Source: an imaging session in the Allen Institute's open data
# A drop of water rouses an idle mouse and rearranges inhibition in its visual cortex

This mouse worked for seven minutes and then mostly stopped. It had been licking for water each time a striped pattern changed, 21 times in a row. For the rest of the hour it mainly sat still and let most changes pass. The task has a rule for this: after ten misses, the next change comes with a free drop. The rule fired 24 times, and so the same experiment was repeated by accident about every two minutes. An idle animal was roused and then left to settle.

The inhibitory neurons of its primary visual cortex followed that cycle closely. With each drop, a group concentrated in the middle of layer 2/3 became more active and a group concentrated near the brain surface became less so. The shift lasted while the mouse licked and fidgeted, then faded over about 20 s. A third, deeper group kept signalling the changes of pattern, whether or not the mouse acted on them.

## The circuit and the experiment

Cortical inhibitory neurons fall into a few families. Parvalbumin cells inhibit the bodies of excitatory neurons, and somatostatin cells inhibit their dendrites. VIP cells mainly inhibit other inhibitory cells, especially somatostatin cells, which inhibit them in return. Neurogliaform cells, common in layer 1, spread slow inhibition over the dendritic tufts. Which family is active therefore helps to decide which inputs an excitatory neuron can respond to.

Here the calcium indicator jGCaMP8s was targeted to all these families at once, in a female mouse 145 days old. Eight planes, each 400 µm across and 38 to 302 µm deep, were imaged 10.7 times a second and yielded 840 distinct cell bodies. The recording does not reveal their families, so every assignment below is a guess. Activity is given as ΔF/F, the change in fluorescence as a percentage of a cell's baseline.

The session belongs to the first stage of training in which licking earns the reward (Groblewski et al., 2020, Frontiers in Behavioral Neuroscience). A stationary grating filled the screen and turned by a right angle 343 times, typically every 9 s. The first five changes came with free water, and after that a lick within a second earned it. After its early run of hits, the mouse caught only 29 of the 293 changes that brought no free drop. It never ran for any length of time, and its wheel was still for 91% of the session.

## A free drop changes which cells are active

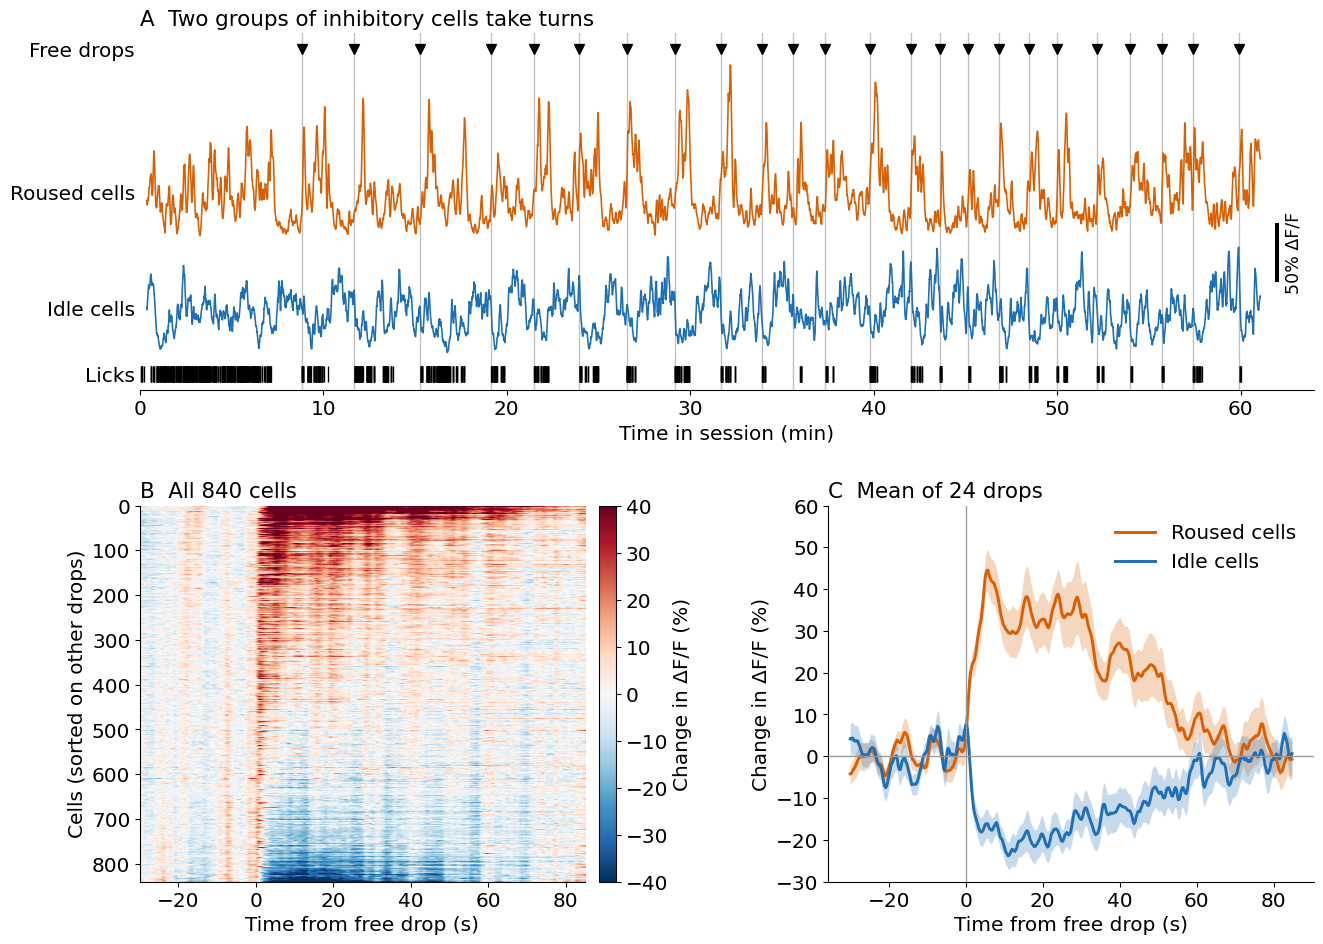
*A: Mean activity of two groups of cells through the hour. B: Each cell's response to a free drop. C: Group responses, with cells chosen on one half of the drops and measured on the other. Shading in all figures is standard error.*

Each of the 24 drops came at least 59 s after the last lick. On 23 occasions the mouse began to drink within 3.5 s. Between 5 and 30 s after the drop, 47% of the inhibitory cells were more active than before and 20% were less active, judged against randomly shifted times. Cells largely kept their roles: the pattern across cells for the first twelve drops matched that for the last twelve with a correlation of 0.89.

The strongest responders form two groups. The 123 "roused cells" rose by more than 20%, and the 99 "idle cells" fell by more than 10%. These are the two ends of a continuum. On drops not used to choose them, roused cells rose by 35% and idle cells fell by 19%, moving in those directions on 23 and 21 of the 24 drops. Both groups took about a minute to return.

Much of that minute reflects what the mouse went on to do. It typically licked or moved, on and off, for about 40 s, and half of the drops were followed by an earned reward. When no more water came, both groups were still displaced by about 11% after 30 to 40 s, but on nine of those twelve occasions the mouse had also licked or moved 20 s or more after the drop.

The effect belonged to the cell bodies themselves. Raw fluorescence rose by 17% in roused cells and fell by 9% in idle cells, while the surrounding mesh of fibres, the neuropil, changed by 3% or less.

Water did not seem essential. On eight occasions the resting mouse fidgeted without licking or being rewarded, and the cells shifted in a weaker, more variable version of the same pattern. Its correlation with the drop pattern was 0.72, whereas random moments of rest rarely exceeded 0.47. The likeliest cause is therefore general arousal, for which the drop is a dependable trigger. Pupil size was not available to confirm this.

## The two groups oppose each other and favour different depths

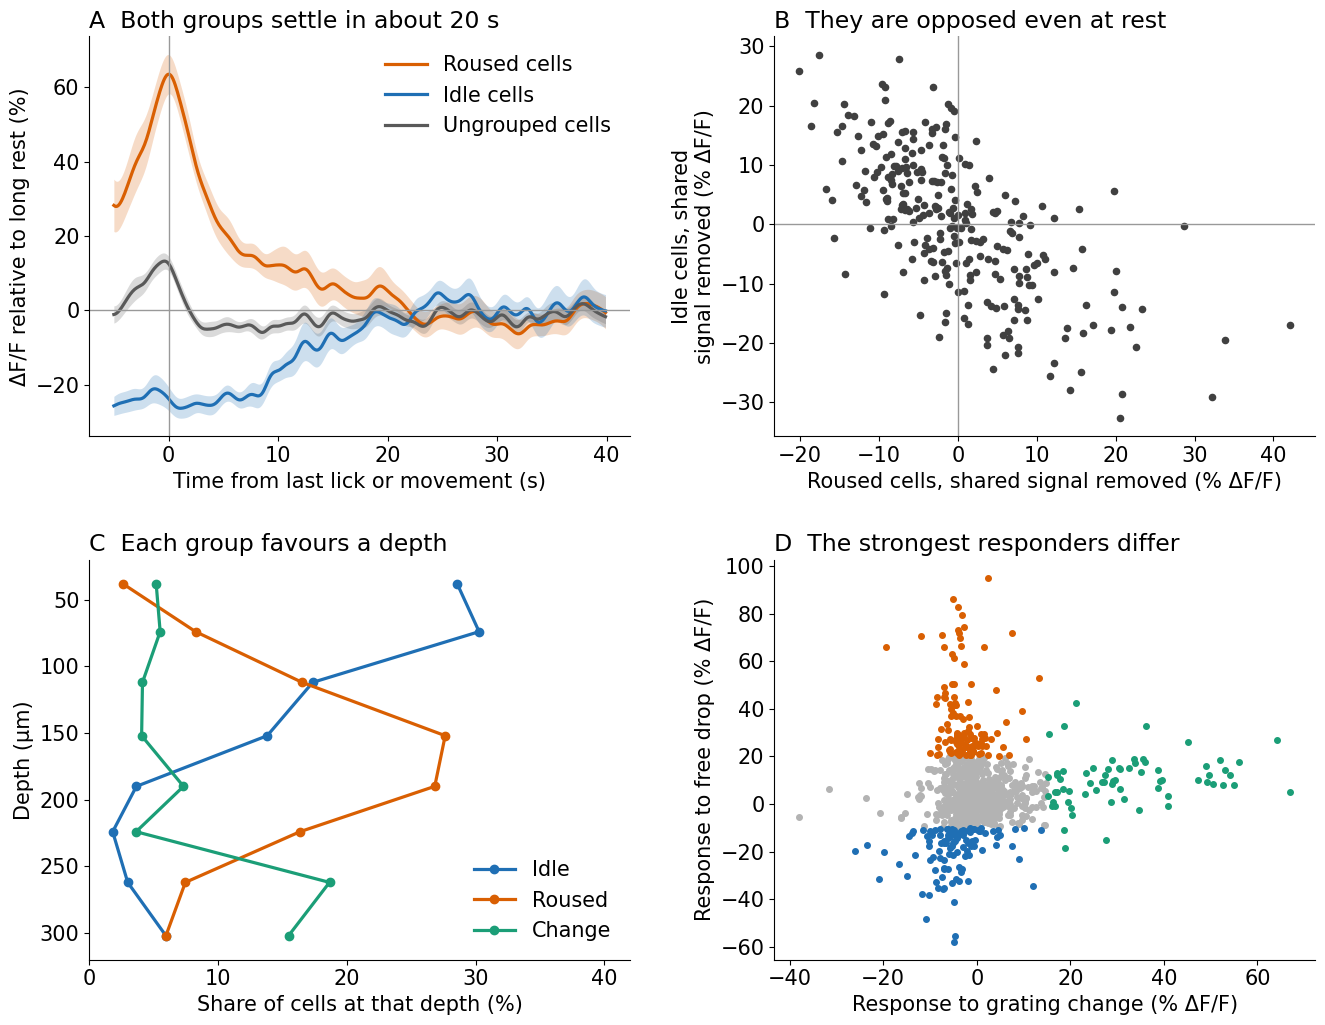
*A: Recovery after 19 bouts of activity that were followed by at least 40 s of stillness. B: Each dot is 5 s of long rest, after removing the signal shared with ungrouped cells. C: Depth of the three groups; change cells are described in the next section. D: Each dot is one cell, coloured as in C, with ungrouped cells in grey.*

Roused cells stayed close to the animal's actions. After the last lick or movement of a bout, they lost half of their extra activity in 3.7 s (95% interval 3.0 to 5.3 s). Idle cells remained fully suppressed for about 8 s and needed 11.8 s to recover halfway (9.5 to 16.6 s). Roused cells had a slow tail too, and both groups were back to their resting level by about 20 s.

Much of the difference in speed seems to come from a signal that the whole population shares. Ungrouped cells were 11% above rest as a bout ended, then 5% below it for several seconds. Such a swing would hasten the fall of roused cells and delay the recovery of idle cells. Measured against the ungrouped cells, the two groups recovered halfway in about 5 and 8 s, no longer a reliable difference.

Both groups also stayed displaced in the pauses after a free drop. Counting only moments at least 5 s after any movement, the rise of the roused cells shrank from 35% to 14%. The fall of the idle cells barely changed, from 19% to 16%. Movement thus comes with a large burst in the roused cells, and beneath it lies an opposite shift of the two groups that outlasts it.

The opposition continued during long rests, hidden under fluctuations that lifted most cells together. Taken as they were, the two groups were uncorrelated at rest. With the signal shared by the ungrouped cells removed, one fell as the other rose (correlation −0.7, or −0.3 with the neuropil as the reference). Roused cells may hold idle cells down directly, or a slowly clearing neuromodulator may act on both. The recording cannot separate the two.

The groups also favoured different depths. Idle cells made up nearly 30% of the cells at 38 to 74 µm, roughly layer 1, but only 3% of those at 190 µm and below. Roused cells peaked at 152 to 190 µm, where they made up 27%, against 6% in layer 1. Counting every reliable response, falls outnumbered rises in layer 1 (39% against 22%). From 190 µm down, rises won by 58% to 9%.

Other work suggests who these cells are. VIP cells across the cortex respond to reward, and more strongly when the pupil dilates more (Szadai et al., 2022, eLife), which makes them good candidates for the roused group. Bugeon et al. (2022, Nature) found that some putative neurogliaform cells and layer 1 VIP cells prefer quiet states. They also found that subtypes preferring rest express more inhibitory receptors for acetylcholine. A release of acetylcholine could thus push the two groups in opposite directions.

The surface bias of the idle cells is nonetheless unexpected. In that study, the family containing neurogliaform cells was on average more active during running, and subtypes preferring rest kept less of their axon in layer 1. If the idle cells do inhibit dendritic tufts, each drop could leave those tufts more open to feedback from other areas for tens of seconds. Neither acetylcholine nor dendrites were measured here.

## A few cells announce each change, and most then dip

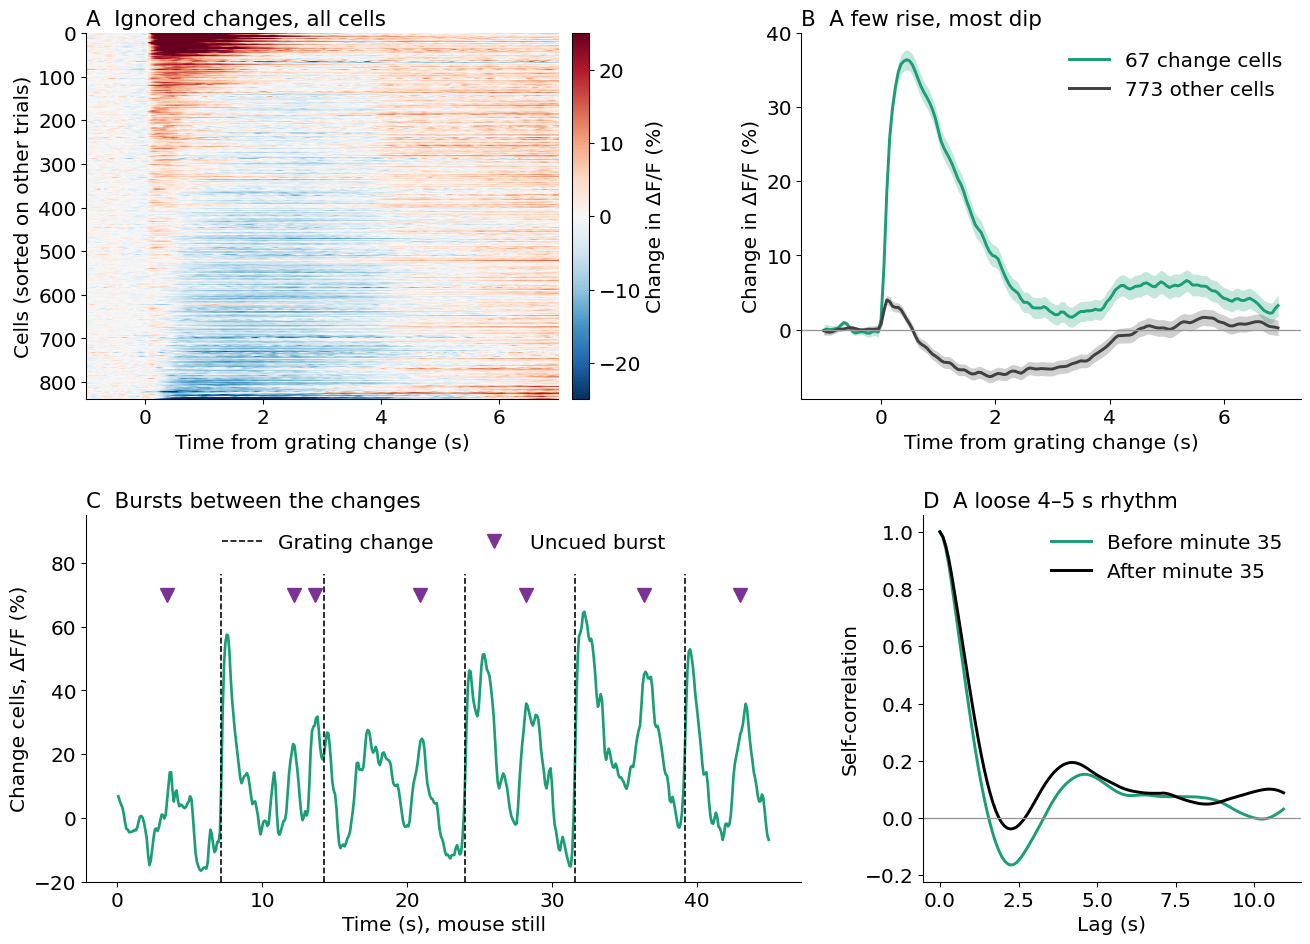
*A, B: Responses to 194 changes during which the mouse neither licked nor moved. C: A stretch of rest chosen for its many bursts. D: Similarity of the change cells' activity to itself at later times, with the average response to the grating removed.*

The many ignored changes show what the circuit does with a visual event when no action or reward follows. Nearly half of the cells gave a brief rise in the first 0.3 s, a count that light from the neuropil may inflate, but strong responses were rare. Just 67 "change cells", 8% of the population, rose by more than 15% during the first second. They supplied 59% of the summed increase across cells. Their signal began within about 70 ms, peaked at 36% after 0.45 s and had halved by 1.5 s. Of the 67, 64 answered at least three of the four gratings used.

Change cells were concentrated deep, making up 17% of the cells at 262 to 302 µm and 5% of those above. They rose modestly after a free drop, by 10% on average, but only nine of them would have qualified as roused or idle cells.

For most inhibitory cells, the longer-lasting effect of a new pattern was less activity. Between 1.5 and 3 s after a change, 60% of all cells were below their previous level and 7% were above it. The dip averaged 6% at its deepest and was over by about 4.5 s. It included 106 of the 123 roused cells, and it was present in raw fluorescence too.

Somatostatin cells are known to respond strongly to high-contrast drifting gratings of any direction, while many VIP cells are suppressed by them (Millman et al., 2020, eLife). Change cells may well be somatostatin cells that inhibit their inhibitory neighbours and also reduce the excitation those neighbours receive. The widespread dip could equally reflect adaptation in the excitatory input.

The mouse's lapses did not come from a loss of this visual signal. Change cells as a group rose within 0.3 s on all 194 ignored changes. That early response was 29% when the mouse had licked in the past 25 s, and also 29% when it had not licked for over 50 s. It was no smaller late in the session.

The response may have been slightly larger when the mouse was about to act. On 14 hits with no early licking or wheel movement, it averaged 32% in the first quarter second, against 27% on 83 comparable misses, a borderline difference with so few hits. The roused and idle cells, for their part, said little about whether the next change would be caught once recent licking was known. Of the 29 later hits, 26 came within 15 s of an earlier lick, and adding the activity of the two groups hardly improved that prediction.

## The change cells also burst without a change

While both mouse and screen were still, the change cells rose together by 20% or more about eight times a minute. These 186 uncued bursts lasted as long as responses to real changes, about 1.6 s. They were smaller, at 32% against 52% from trough to peak, and they rose half as steeply.

Their timing was loosely rhythmic. A burst typically came 4.2 s after the previous burst or response, with half of the intervals between 3.6 and 5.4 s. A weak repeat at 4 to 5 s appeared both early and late in the session, and it died out after one cycle. That suggests a circuit that needs a few seconds to recover from each burst. The dip after a real change lasts about as long and may be the same recovery.

Ungrouped cells rose during the uncued bursts too, by about 16%, so these look like events of the whole local network. Their source is unknown. Tiny wheel twitches accompanied fewer than a fifth of them, though that is at least twice the chance rate. Small eye movements across the stripes, or brief flickers of arousal, could account for more.

## The standing pattern stays legible

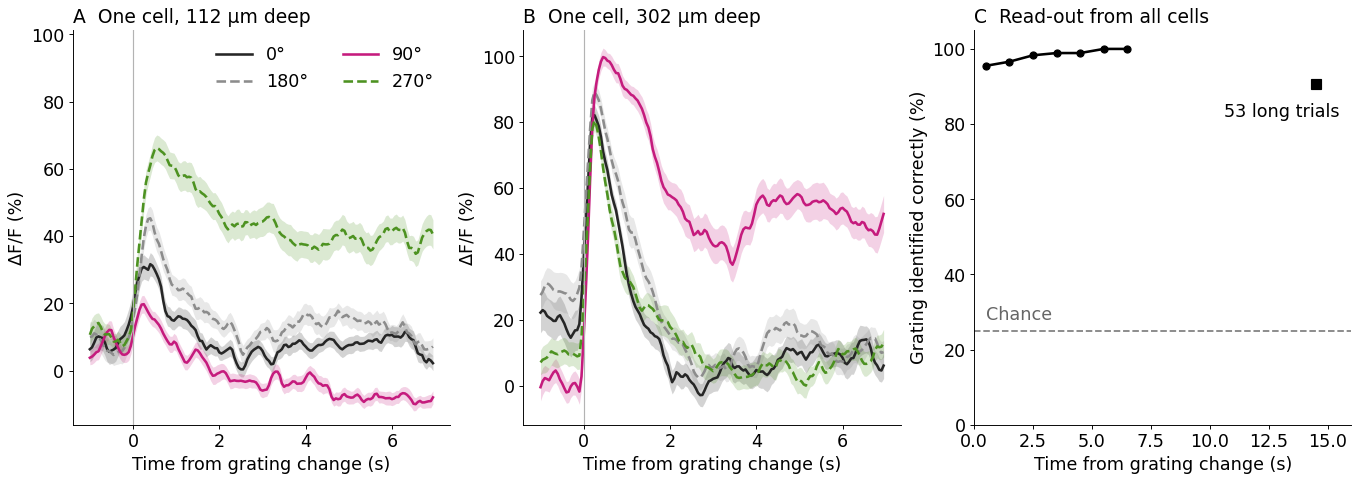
*A, B: Two of the most selective cells. Gratings 180° apart have the same orientation. C: Accuracy of a linear read-out on trials it was not trained on.*

Although the large response was over in two seconds, the cells continued to register what was on the screen. Between 3 and 7 s after a change, 77% of them differed reliably among the four gratings. The typical gap between such a cell's best and worst grating was 16%. Population activity at 6 to 7 s identified the grating on all 177 quiet trials tested, compared with 96% during the first second and 25% by chance. Accuracy was still 91% after 14 s. Twenty cells picked at random were enough for 74%.

The surprise is what they distinguished. The four gratings comprise two orientations, each in two versions that should differ only in where the black and white bars fall. Yet 61% of cells told the two versions of an orientation apart. The deep cell in the figure answered every change briskly, then stayed active for only one of the four patterns.

Inhibitory cells are often described as pooling their neighbours' activity and losing such detail. These cells apparently retained a signal about which parts of their receptive fields were light or dark, perhaps refreshed by small eye movements. For one pair of gratings, the neuropil's preference shifted smoothly across the field, as a map of visual space would predict. That gradient explained over 40% of the variation in the neuropil, against about 5% for the other pair. Cell bodies followed the same gradient, but it explained only 4% of their much larger differences, so each cell may draw on its own biased set of inputs.

This code largely survived the change of state. A read-out trained on the resting mouse identified 88% of gratings on rewarded trials.

## Unusual cells and unresponsive cells

The three cells most strongly suppressed by a change, by 27 to 39%, were among the largest in the sample. They measured 14 to 16 µm across, against a median of 11 µm. When the gratings ended, their raw fluorescence climbed 28 to 65% above its task average, against 11% for the typical cell. They resemble the Sncg family, which includes large cholecystokinin cells and which Bugeon and colleagues found to be almost exclusively inhibited by gratings. The link is tentative, because the next most suppressed cells were of ordinary size.

Most cells fluctuated continuously, and sparse activity was confined to the upper planes. Ten of the 77 cells at 38 µm stayed near baseline most of the time, with a few to a few dozen large events in the hour, each lasting about 2 to 3.5 s. No cell below 152 µm was so sparse. Two of the ten had 32 of their 34 events during long stillness, which filled only 44% of the session. Across all ten the bias was mild, at 58% of events.

Very few cells were indifferent to the screen. Fewer than 3% showed neither a response to changes nor a preference among gratings. Only seven of the 840 also lacked a response to the free drop, although wholly silent cells may have escaped detection.

## What this session suggests

In this one mouse, the inhibitory population carried three signals at once: a report of change lasting a second or two, a steady report of the pattern on the screen, and a probable record of arousal that outlasted movement by up to 20 s. The strongest change signals and the strongest arousal signals lay mostly in different cells, which favoured different depths. Whenever the mouse settled into rest, the visual signals persisted while the balance among inhibitory cells shifted towards layer 1. Whether the brief reversal of that balance after a reward helps the animal learn is a question that one session cannot answer.

